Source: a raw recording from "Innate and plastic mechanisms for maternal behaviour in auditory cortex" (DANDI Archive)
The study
Mouse pups away from the nest emit ultrasonic distress calls, and virgin females co-housed with a mother and litter can learn to retrieve them. The authors imaged calcium in excitatory or inhibitory neurons of auditory cortex in female mice during tones, recorded pup calls and calls morphed in tempo, asking how much sensitivity to calls is innate and how experience and oxytocin shape it.

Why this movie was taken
It is one of many recordings across mice, stages and sounds. This C57BL/6 virgin had just begun to retrieve pups; she was tested every 12 hours. Pup calls with changed intervals between syllables were played, but sound times are not stored. In vivo two-photon imaging, one grey panel: a calcium indicator (not named) in excitatory neurons brightens as calcium rises with firing. The clip is a 59.14 s excerpt (232 frames, about 3.9 per second; raw frames 461-694 of 820). A running mean of 3 frames (0.8 s) and slight smoothing blur fast changes. Contrast is fixed, gamma 0.7; motion and bleaching are uncorrected. Scale is not recorded; the picture may be rotated or mirrored. Nobody chose it for what it shows, so it may be uneventful.

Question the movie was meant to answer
Do excitatory neurons in auditory cortex respond to pup calls of altered tempo at this stage, and which ones?

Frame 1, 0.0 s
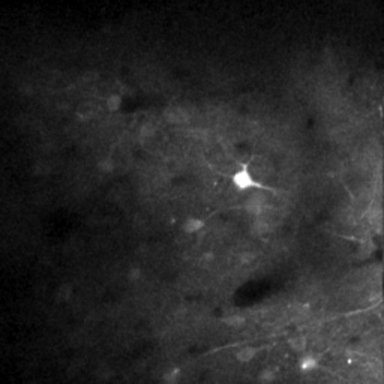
These excitatory neurons of auditory cortex, lying in a living female mouse that has just begun retrieving pups, turn sound-driven input from thalamus and neighbouring cortical cells into spikes. Each spike opens voltage-gated calcium channels, so calcium jumps in the soma and, with indicators of this kind, typically takes a second or so to clear; the indicator therefore reports bursts of firing rather than single syllables. Local inhibition, known from other work, keeps such firing sparse and sharpens it in time. The experiment asks whether calls with altered gaps between syllables still drive these cells, and which ones.

At this moment most neurons look near rest: their somata are only slightly brighter than the surrounding neuropil, the mesh of fine dendrites and axons. One neuron stands out, its soma saturated and several dendrites filled. It may be firing, but such steady filling could equally mean heavy indicator expression or chronically high calcium in an unhealthy cell; only its changes over time can separate these. A dimmer neuron nearby sends out a thin curved process, and longer neurites cross the tissue beyond the large unlabelled gap, probably a blood vessel. A single frame cannot show a response to sound.

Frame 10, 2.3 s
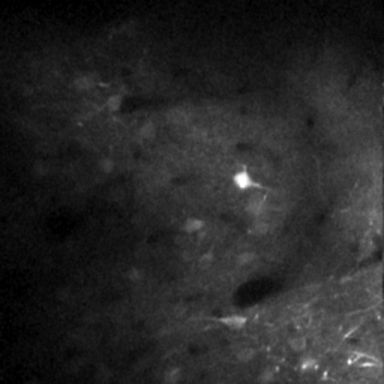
The strongly filled neuron is probably clearing calcium from a burst that ended just before the clip. Its fine dendrites fade first, and the saturated part of its soma shrinks by about half within 2 s. The neuron beyond the vessel dims in the same way. Movement explains this poorly, because the vessel, the small capillaries and several dim somata keep their place and contrast, while the tissue slides by less than a tenth of a soma's width. Somata in other work also change rather little in brightness when displaced by a few micrometres (PMC7318612). The fading dendrites therefore do report falling calcium, which weakens the idea of fixed, heavy expression.

New activity begins beside the vessel. The neuron just below it brightens from about 2.0 s and is up by half at 2.3 s, still climbing, with its tapering process. Short neurites and beaded puncta beyond the vessel light up from about 1.5 s, and a soma near the dark band, probably another vessel, nearly doubles with its short process. These are probably separate cells firing within about a second of one another; without sound times, no response to calls can be assigned.

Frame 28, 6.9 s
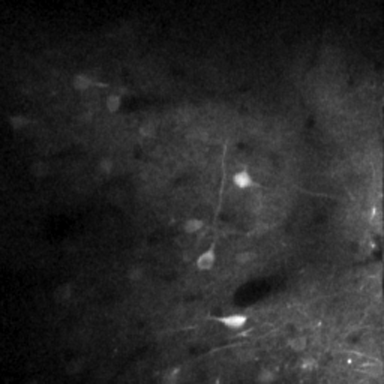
A pyramidal-shaped neuron between the vessel and the strongly filled cell very probably fires a burst. Between 6.1 and 6.9 s its faint soma about doubles into a ring, the calcium-reporting cytoplasm around a darker nucleus, and its long, straight, probably apical dendrite lights up with it. In pyramidal cells, spikes travel back into such dendrites and open calcium channels there, which would explain soma and dendrite brightening together. Neighbouring somata and the capillaries stay constant, so a change of focus is a much weaker explanation.

The neuron below the vessel climbs for more than two seconds to a plateau at about 4.6 s, more than four times its resting brightness, and lights up a tapering process and branches that run along and away from the vessel. So long a climb suggests repeated spikes. It has begun to dim by 5.4 s, its branches before its soma. The soma near the dark band also rises a second time, between 4.6 and 5.6 s, while the soma beside it holds steady.

The strongly filled neuron keeps dimming and leaves saturation by about 6 s, as expected if its earlier burst is still clearing. No neuron's activity can be tied to a call.

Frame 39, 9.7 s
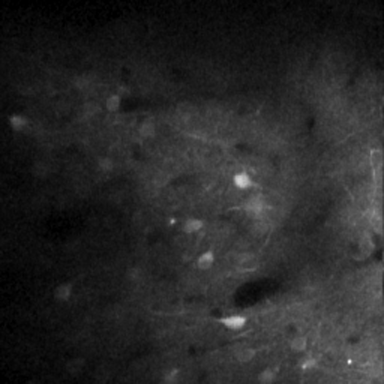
Calcium now clears from the neurons that have just fired, and a few others become active. The pyramidal-shaped neuron peaks near 7.4 s and then loses roughly half of its rise in two to three seconds; its long dendrite fades sooner, mainly between 7.9 and 8.7 s. Thin dendrites typically clear calcium faster than somata; in layer 5 pyramidal cells of visual cortex, too, calcium signals are slower in the soma (PMC6974354). This order, together with a soma that stays sharp and in place, supports a burst rather than a dendrite passing through the imaging plane.

A far soma with a short process, toward the field's edge, rises to more than twice its brightness around 7–8 s, and another soma at the edge brightens too. The soma near the dark band fades with its process. Below the strongly filled neuron, a diffuse patch sharpens between 8.7 and 9.2 s with thin processes on either side, probably an active cell just outside the plane. The neuron below the vessel dims steadily without a change of outline, fitting slow clearance. No response to calls can be identified.

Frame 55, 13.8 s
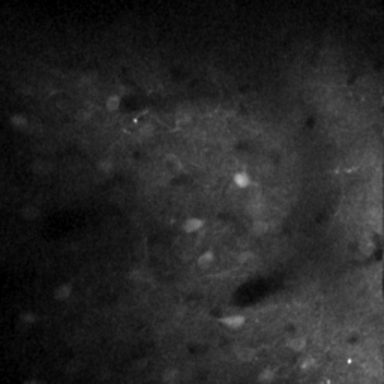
This is a quiet stretch in which calcium mostly clears and no soma in view fires strongly. The neuron below the vessel loses about half of its remaining brightness yet keeps its sharp outline, while its process thins away; the pyramidal-shaped neuron and the strongly filled neuron fade more slowly. The vessel and the dim somata between them do not change, so this is calcium clearance rather than defocus. A decline lasting many seconds implies many spikes or slow recovery, because the indicator usually clears faster after a single spike.

Only thin elements show new activity. The patch below the strongly filled neuron fades with its side processes by 12.5 s, as if the out-of-plane cell has stopped firing. From 12.5 s a bright spot with a thin curved process appears near the soma beside the dark band, and a beaded neurite emerges beyond the vessel. The beads could be axonal boutons in which calcium rises with each spike, or swellings along a thin dendrite; nothing here separates the two. Sparse firing with most cells silent is usual in auditory cortex (PMC2214813, in awake rats).

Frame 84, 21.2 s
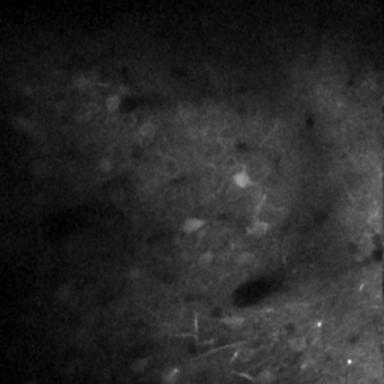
Small groups of neurites light up and fade at different times and places, which looks like individual neurons firing rather than the whole tissue moving. Branches beyond the vessel and a straight process beside the strongly filled neuron brighten by 16.4 s and are mostly gone by 18.7 s. Other neurites follow below the vessel from about 19.5 s. The large vessel, the capillaries and a tiny bright spot near the field's edge barely change throughout. Spikes spreading into dendrites of cells lying outside the plane would probably explain these neurites.

Two somata probably fire as well. One near the field's edge doubles with its process between 15 and 17.4 s, then fades. The diffuse cell below the strongly filled neuron, quiet for the first 20 s, starts to brighten with its dendrite only at about 21.0 s. The neuron below the vessel has now nearly returned to its resting level, completing a slow calcium clearance of some 15 s. Without sound times, none of this activity can be tied to calls.

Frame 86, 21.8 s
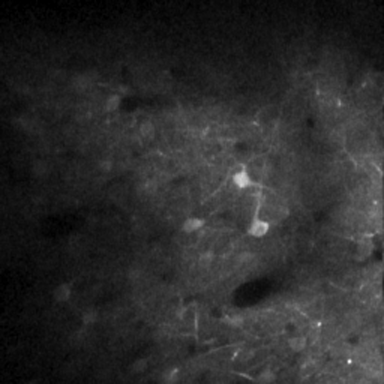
Many neurons fire together here, in the largest synchronous rise of calcium so far. Within about 0.6 s the strongly filled neuron brightens by nearly half and fills fine dendrites on both sides, the cell below it about doubles, and thin neurites light up among the cells and beyond both vessels. Almost nothing dims at the same time, and the tissue does not slide; a plane moving in depth should remove some structures while revealing others. Shared drive is therefore the better explanation. It could be a sound, a burst of activity spreading through the local network, or a change in the animal's state.

The cell below the strongly filled neuron shows the burst well. Its soma becomes a ring around a darker nucleus as calcium rises in the cytoplasm, and its thick, probably apical dendrite brightens with it, as expected if spikes travel back from the soma. The spindly profile below the vessel and the neuropil around these cells begin to rise as well. With no sound times, the episode cannot be assigned to a call.

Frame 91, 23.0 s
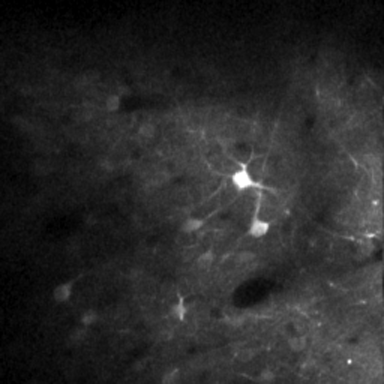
The synchronous burst builds, and the strongly filled neuron fires hard enough to saturate. Its soma climbs to the display's limit by about 22.8 s, and a star of dendrites lights up around it, showing the arbor that had been too dim to see. This argues against permanently high calcium in this cell: it had been far from saturation a second and a half earlier.

Other cells join on the same time scale. The cell below rises in two steps, with a short pause near 22.5 s before climbing again, which suggests repeated spikes. The far soma with the short process brightens steadily, and the spindly profile below the vessel doubles and sharpens. The straight neurite beside it fades, as thin neurites do soon after a brief event.

The ring in the cell below fills in by about 22.3 s. Calcium or indicator signal reaching the nucleus, or glow from the bright cytoplasm above and below it, could do this without any movement. Shared synaptic drive probably recruits the group; whether a call supplied it cannot be told.

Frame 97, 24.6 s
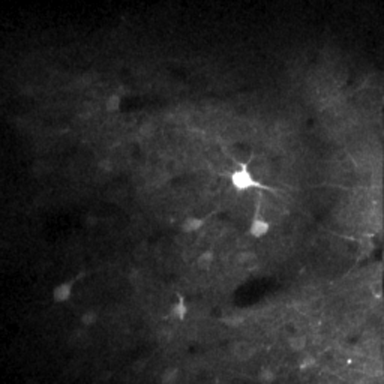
The shared burst passes its peak, and calcium starts to clear first from the thinnest parts. The strongly filled neuron's soma stays saturated and its thick stumps persist, but its thin dendrites fade progressively from about 23.8 s. Thin processes have much membrane, and so many pumps, for their volume, which would let them clear before the soma; saturation also hides any early loss in the soma.

The cell below follows the same order. A faint straight stretch in line with its thick dendrite, probably the distal part of the same apical dendrite, disappears first; the nearer segment then dims, and the soma, which peaks at about 23.3 s, falls more slowly. The spindly profile peaks at about 23.6 s and begins to dim.

The far soma with the short process does the opposite. It keeps climbing, by more than half over this interval, while its neighbours fade, so it probably goes on firing after the others. A new thin neurite crossing the tissue beyond the filled neuron from about 24.1 s is probably another briefly active cell.

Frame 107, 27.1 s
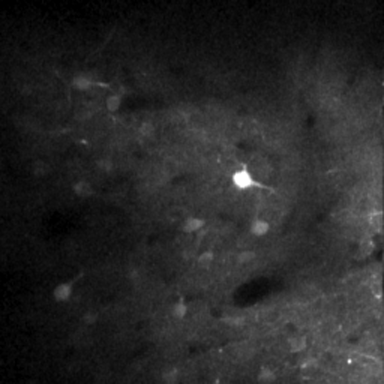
A soma near the dark band very probably fires a burst while the cells of the earlier episode recover. It about doubles between 26.1 and 27.1 s, together with its short process and a few faint thin neurites, and the same soma and process brightened in the first seconds of the clip. The soma right beside it does not change, which a shift of the tissue could hardly achieve. The process shows slightly before the soma looks bright, perhaps because calcium rises faster in a thin process than in the larger soma.

Elsewhere calcium clears. The cell below the filled neuron falls by about half of its rise in two to three seconds, and the spindly profile does much the same; in both, the processes fade more than the somata. The filled neuron stays saturated, so many spikes or slow extrusion may be holding its calcium high. Neurites beyond the large vessel come and go in this interval, probably dendrites and axons of cells that are briefly active outside the plane. None of this can be linked to calls.

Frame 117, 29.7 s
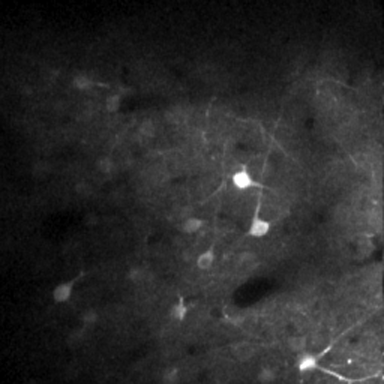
A neuron beyond the large vessel almost certainly fires a burst, the clearest so far. Its soma and two thick dendrites light up between 27.1 and 27.6 s and climb to near saturation by about 28.9 s, while the tiny bright spot beside it, the vessel and most other somata hold steady. A movement would hardly reveal one cell alone, and the continued climb suggests repeated spikes.

Between 29.2 and 29.7 s a group follows: the cell below the filled neuron with its long, probably apical dendrite, a ring-shaped pyramidal neuron nearby, the spindly profile and many thin neurites. This is a second synchronous rise, almost as widespread as the one near 21.5 s and about eight seconds after it, and again almost nothing dims. Several cells take part in both, while the neuron beyond the vessel fired before this one and not in the first, so membership is only partly fixed. Shared sensory or internal drive could cause it, but without sound times calls cannot be implicated.

The soma near the dark band peaks at about 27.4 s and then fades slowly, while its neighbour stays constant. That supports a true burst in that cell.

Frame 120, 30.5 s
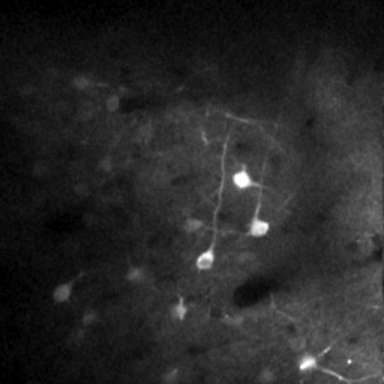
The ring-shaped pyramidal neuron very probably fires a strong burst, its second in the clip. Its soma about doubles between 29.7 and 30.5 s, to more than three times its resting level, yet keeps its size and its darker nucleus. Its long, straight, probably apical dendrite lights up along the course it showed near 7 s, as expected if spikes travel back from the soma and open calcium channels along the shaft. The frame averaging could turn one abrupt jump into this ramp.

The rest of the group is already turning over. The cell below the filled neuron peaks at about 30.2 s and starts down. A soma left of the pyramidal neuron, invisible until now, rises to about twice its resting level. An oblique branch crossing the pyramidal dendrite and neurites beyond the filled neuron fade, while others appear beside the vessel and between the two pyramidal somata. Different thin neurites reaching their peaks at different moments would produce this exchange, since vessels, capillaries and dim somata do not move. The neuron beyond the vessel stays bright but loses its distal dendrites first. No call can be linked to the burst.

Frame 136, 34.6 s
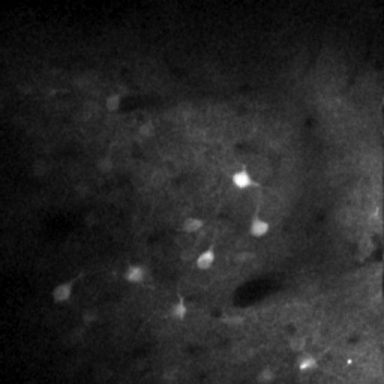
Calcium clears from most neurons that fired around 27–30 s, but part of the group fires again. The cell below the filled neuron and the spindly profile both turn upward at about 32.4 s and peak together near 33.0 s, only three seconds after their last peak. The pyramidal neuron and the neuron beyond the vessel pause in their decline near 31–32 s, perhaps with a few extra spikes.

The ring-shaped pyramidal neuron shows clearance best. Its apical dendrite fades from 31.2 s and is barely visible by 34.6 s, while its soma stays in place and dims more slowly. Thin dendrites typically clear calcium faster than somata because they have more membrane, and pumps, per volume. Its ring evens out because the cytoplasm falls by about a third while the nucleus stays nearly as bright, so nuclear calcium or indicator probably recovers more slowly; a small change of focus cannot be excluded. The neuron beyond the vessel also loses its dendrites, mostly by 33.3 s, before its soma.

The soma left of the pyramidal neuron, which rose slightly at 30 s, starts a second and steeper climb between 33.8 and 34.6 s while its neighbours hold or fall, which favours a burst in that cell. No link to calls can be made.

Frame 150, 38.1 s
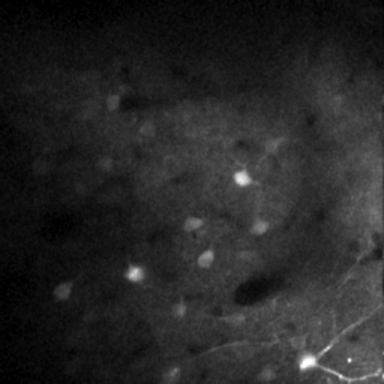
The neuron beyond the large vessel very probably fires a second burst, about ten seconds after its first. Its soma and the same two thick dendrites brighten abruptly between 36.9 and 37.6 s and climb further by 38.1 s, while the tiny bright spot beside it stays constant. Several thin neurites appear around it at nearly the same time, along with a small soma near the field's edge and a diffuse cell beside the strongly filled neuron. Shared drive could recruit them together, though a depth shift may add some. The ten-second gap might reflect sound presentation or spontaneous activity, and one repeat cannot decide.

The soma left of the pyramidal neuron climbs to near saturation by about 36.4 s and holds there while its neighbours dim, which strengthens its case for firing and suggests repeated spikes.

The pyramidal neuron and the cell below the filled neuron keep fading without a new rise. The spindly profile fades too, losing a side process it showed near 35.8 s. Calcium clearance fits, with some defocus possible.

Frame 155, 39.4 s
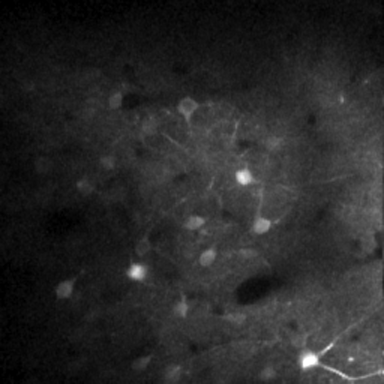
Several neurons fire in quick succession, and the brain shifts slightly at the same time, perhaps because the animal moved. A ring-shaped soma with a tapering process begins to rise at about 38.4 s, before the tissue has moved, and about doubles by 39.0 s, so it very probably fires. A second, fainter ring appears above the near-saturated soma around 38.7 s and weakens again. Many thin neurites light up around both.

From 38.7 s somata and vessel slide together by about a sixth of a soma's width, and the tiny spot beyond the large vessel dims and blurs a little. Some change of depth may come with this, so neurites that first show during the slide are weaker evidence of firing. Movement and activity may also share a cause, since body movements and arousal are known to influence auditory cortex.

The cell below the filled neuron first shows a side process, then its soma and probable apical dendrite brighten from 39.2 s. It rose before near 21, 29.5 and 32.5 s, so its gaps are unequal and no fixed rhythm is evident. Sound, spontaneous activity or movement could each drive it.

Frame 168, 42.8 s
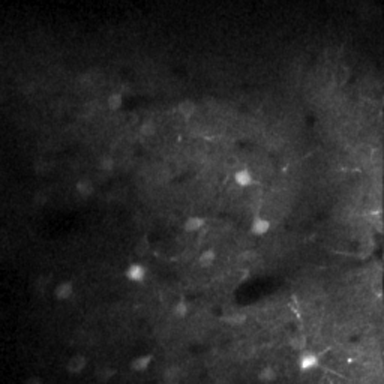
The cell below the filled neuron very probably fires and then clears its calcium. Its soma and probable apical dendrite peak near 40.0 s, at more than twice the level just before, then dim over three seconds, the dendrite fading more than the soma. The spindly profile rises and falls with it, as it did in three earlier episodes, and the soma left of the pyramidal neuron also reaches its highest level, at about 40.2 s. Cells this consistent in firing together probably share input.

The neuron beyond the vessel stays nearly saturated while its two thick dendrites fade from about 41 s, which fits faster clearance in the processes. The ring-shaped soma with a tapering process dims over the same seconds. The small sideways shift of the tissue largely reverses between 41.7 and 42.8 s, so it may contribute to fine changes then, but the vessel and dim somata stay recognisable.

A soma near the field's edge doubles with its process between 40.4 and 41.5 s, the same cell that fired near 16 s, and then fades. A beaded, branching neurite lights up beside the vessel by 42.2 s, perhaps an active axon. No call can be linked.

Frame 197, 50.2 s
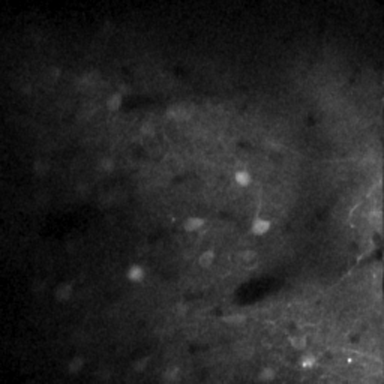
The cell below the filled neuron fires again after a long decline. It falls until 48.4 s, then its soma and straight, probably apical dendrite brighten together, nearly doubling by 49.4 s, before weakening. Its rises so far, near 21, 29.5, 32.5, 39.5 and 48.5 s, follow a silent first 20 s and come 3 to 9 s apart, so they do not form a steady rhythm. The spindly profile, its usual partner, hardly responds this time.

The filled neuron and the diffuse cell beside it rise together slightly earlier, the filled neuron by about a quarter between 46.8 and 47.6 s. A thin process runs between them, and either cell could be the main source. Activity therefore passes from one small set of cells to another rather than through the whole group.

The neuron beyond the large vessel does not join. It dims steadily to about half its peak, leaving bright granules in its soma, while the tiny spot beside it stays bright; calcium is probably clearing after its 37 s burst. The soma left of the pyramidal neuron clears too. Beaded spots beyond the vessel flare near 45.3 s and are mostly gone by 47.6 s, probably active axons or thin dendrites.

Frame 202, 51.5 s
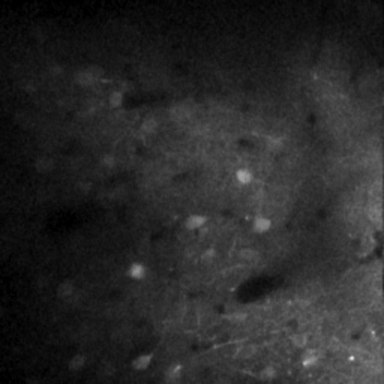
The brain shifts sideways again, probably because the animal moved, and new neurites become active as it settles. Somata and vessel slide together by about a fifth of a soma's width between 50.4 and 51.0 s and stay there, unlike the earlier shift, which largely reversed. A small change of depth may accompany the slide, so fine structures that change in that half second are ambiguous.

The neurites that sharpen below the vessel from 51.0 s are easier to read. One long straight process and its short neighbours lie where neurites lit up near 20–22 s, so the same processes are probably active again rather than newly brought into the plane. A soma near the field's edge about doubles with its short process between 50.9 and 51.7 s, and it too fired before, near 16 and 41 s, returning to the same resting level each time. Firing is the better explanation.

The cell below the filled neuron loses most of its probable apical dendrite while its soma dims modestly, which fits clearance after its last burst. The granules in the neuron beyond the vessel now look like one short streak, so they could belong to a process crossing the cell rather than to aggregates.

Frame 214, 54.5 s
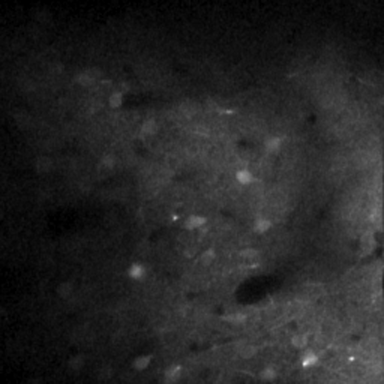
The neuron beyond the large vessel fires a third, weaker burst. Its soma rises by about half between 52.0 and 53.0 s with the same two thick processes, while the tiny spot beside it stays bright. The processes then fade by about 53.5–54.0 s, yet the soma remains brighter than before. Rapid calcium clearance from thin dendrites would give that order. This burst comes about 15 seconds after the second, against ten between the first two, so this cell does not keep a fixed ten-second rhythm.

The tissue stays put in its new position, so the remaining changes are probably activity as well. Branching neurites below the vessel and bright puncta beside it fade by about 53.5 s, as they did after the 20–22 s episode, while another punctum lights up beside a soma above the pyramidal neuron. The diffuse cell beside the filled neuron rises by about a third with several processes, peaks near 53.5 s and then dims; this is the third time it has brightened since 37 s, which makes brief firing more likely than focus.

The cell below the filled neuron keeps dimming toward its resting level, which fits clearance after its last burst. No call can be linked.

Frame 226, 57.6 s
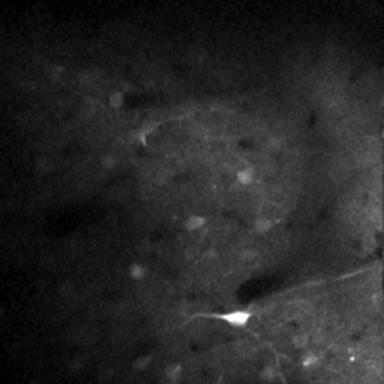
The neuron just below the large vessel almost certainly fires a strong burst, its second, about 54 seconds after it rose near the start of the movie. Its soma was already in view and dim. It brightens from 56.1 s and more than quadruples by 57.6 s, keeping its place and much the same outline while nearby somata hold steady. Its tapering process lights up with it, and so do a long process skirting the vessel and a branch leading away from it. The same set of processes appeared in the first burst, so they very probably all belong to this cell. Spikes spreading back from the soma and opening calcium channels along the branches would explain this. The climb over about a second and a half suggests repeated spikes, though frame averaging stretches it.

A second cell begins to fire near the dark band. From about 57.1 s a branching process lights up beside a faint soma, which stays in place beneath the growing glow, so the branch probably carries a calcium rise of its own. The bright punctum above the pyramidal neuron has faded by 56.1 s. The tissue hardly moves, so movement need not be invoked. Without sound times, the bursts cannot be linked to a call.

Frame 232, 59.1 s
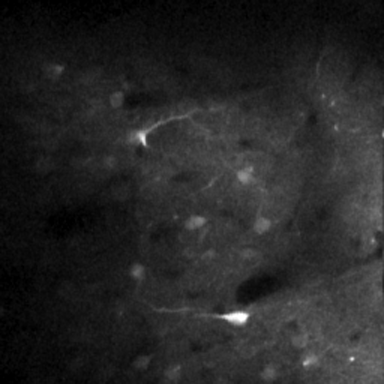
Several neurons are active as the clip ends. The neuron below the vessel has just passed its peak: its soma dims slightly after 58.4 s, while the long process skirting the vessel and the far end of its tapering process fade, as expected if thin dendrites clear calcium first. A straight process that appears from about 58.6 s beyond the taper lies where the spindly profile showed a side process near 35 s, so it probably belongs to that cell, which brightens slightly, and not to the neuron below the vessel.

The branching neurite near the dark band brightens steadily to about 58.6 s, then holds. A haze grows at its base, so it is probably the dendrite of a firing cell whose soma lies just outside the plane. The soma beside the band does not change, which argues against a shift.

The cell below the filled neuron rises by about half between 57.6 and 58.4 s, then weakens, a modest sixth event about nine seconds after the last. The previous gap was similar, but the earlier ones ranged from 3 to 8 s, so two matching intervals do not establish a rhythm. Several neurons clearly fired during the clip; without sound times, whether any responded to altered calls stays open.

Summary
Excitatory auditory cortex neurons convert synaptic input into spikes; calcium then enters somata and dendrites, brightens the indicator and is cleared over seconds. Over this minute firing was sparse, as other work finds in awake auditory cortex (PMC2214813, in rats), but partly coordinated. Two synchronous rises, near 21.5 and 29.6 s, recruited many cells and neurites at once, and smaller ones came near 33, 39–40 and 58 s. The neuron beyond the large vessel fired near 27–29 s, 37 s and, more weakly, 52.5 s. The ring-shaped pyramidal neuron fired near 7 and 30 s, and its dendrite dimmed before its soma. The neuron below the vessel fired from about 2 and 56 s, lighting up the same branches both times.

Movement explains little of this. The vessel, the capillaries and several dim somata keep their place and contrast throughout; the tissue slides sideways by at most about a fifth of a soma's width, around 39 and 51 s. Rises are abrupt and decays slow, and cells brighten without others vanishing. Neurites that came and went were therefore mostly briefly active ones, though small depth changes around the two slides remain possible.

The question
The movie does not answer whether these neurons respond to calls of altered tempo, because sound times are missing and no silent or unaltered-call periods can be compared. It does show which neurons were active: the strongly filled neuron (22.8 s), the cell below it and the neuron beyond the vessel (29.7 s), the ring-shaped pyramidal neuron (6.9 and 30.5 s), the soma left of it (36.4 s, still bright at 42.8 s) and the neuron below the vessel (4.6 and 57.1–59.1 s). The synchronous rises are the best candidates for sound-driven events, but spontaneous network activity or a change in the animal's state could produce them. Preference for one tempo, or an effect of retrieval experience, cannot be judged.

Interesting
1. The cell below the filled neuron is silent for 21 s, then rises near 21, 29.5, 32.5, 39.5, 48.5 and 58 s; the spindly profile joins the first four fully. The gaps of 3 to 9 s are too uneven to show a rhythm, and the whole field shows no period beyond chance. Shared input to these two cells is likely (moderate confidence); its source is unknown. Align all 820 frames to the sound log and compare with silent periods.

2. The strongly filled neuron is saturated at 0 s and from 22.8 to about 34 s but at less than half that level at 21.2 and 59.1 s, with its soma in place. Two other recordings of the same field show it both dim and saturated. It is therefore a cell that fires strongly and clears slowly, not one permanently full of calcium (high confidence). Its decay over more than six seconds, longer than in its neighbours, could reflect sustained spiking or strong buffering; simultaneous electrical recording would decide.

3. The neuron beyond the vessel keeps a bright granule when its soma is dim (59.1 s), and a tiny spot nearby persists here and in the other recordings. These could be lipofuscin or indicator aggregates. Confidence is low; spectral imaging and later histology would test it.

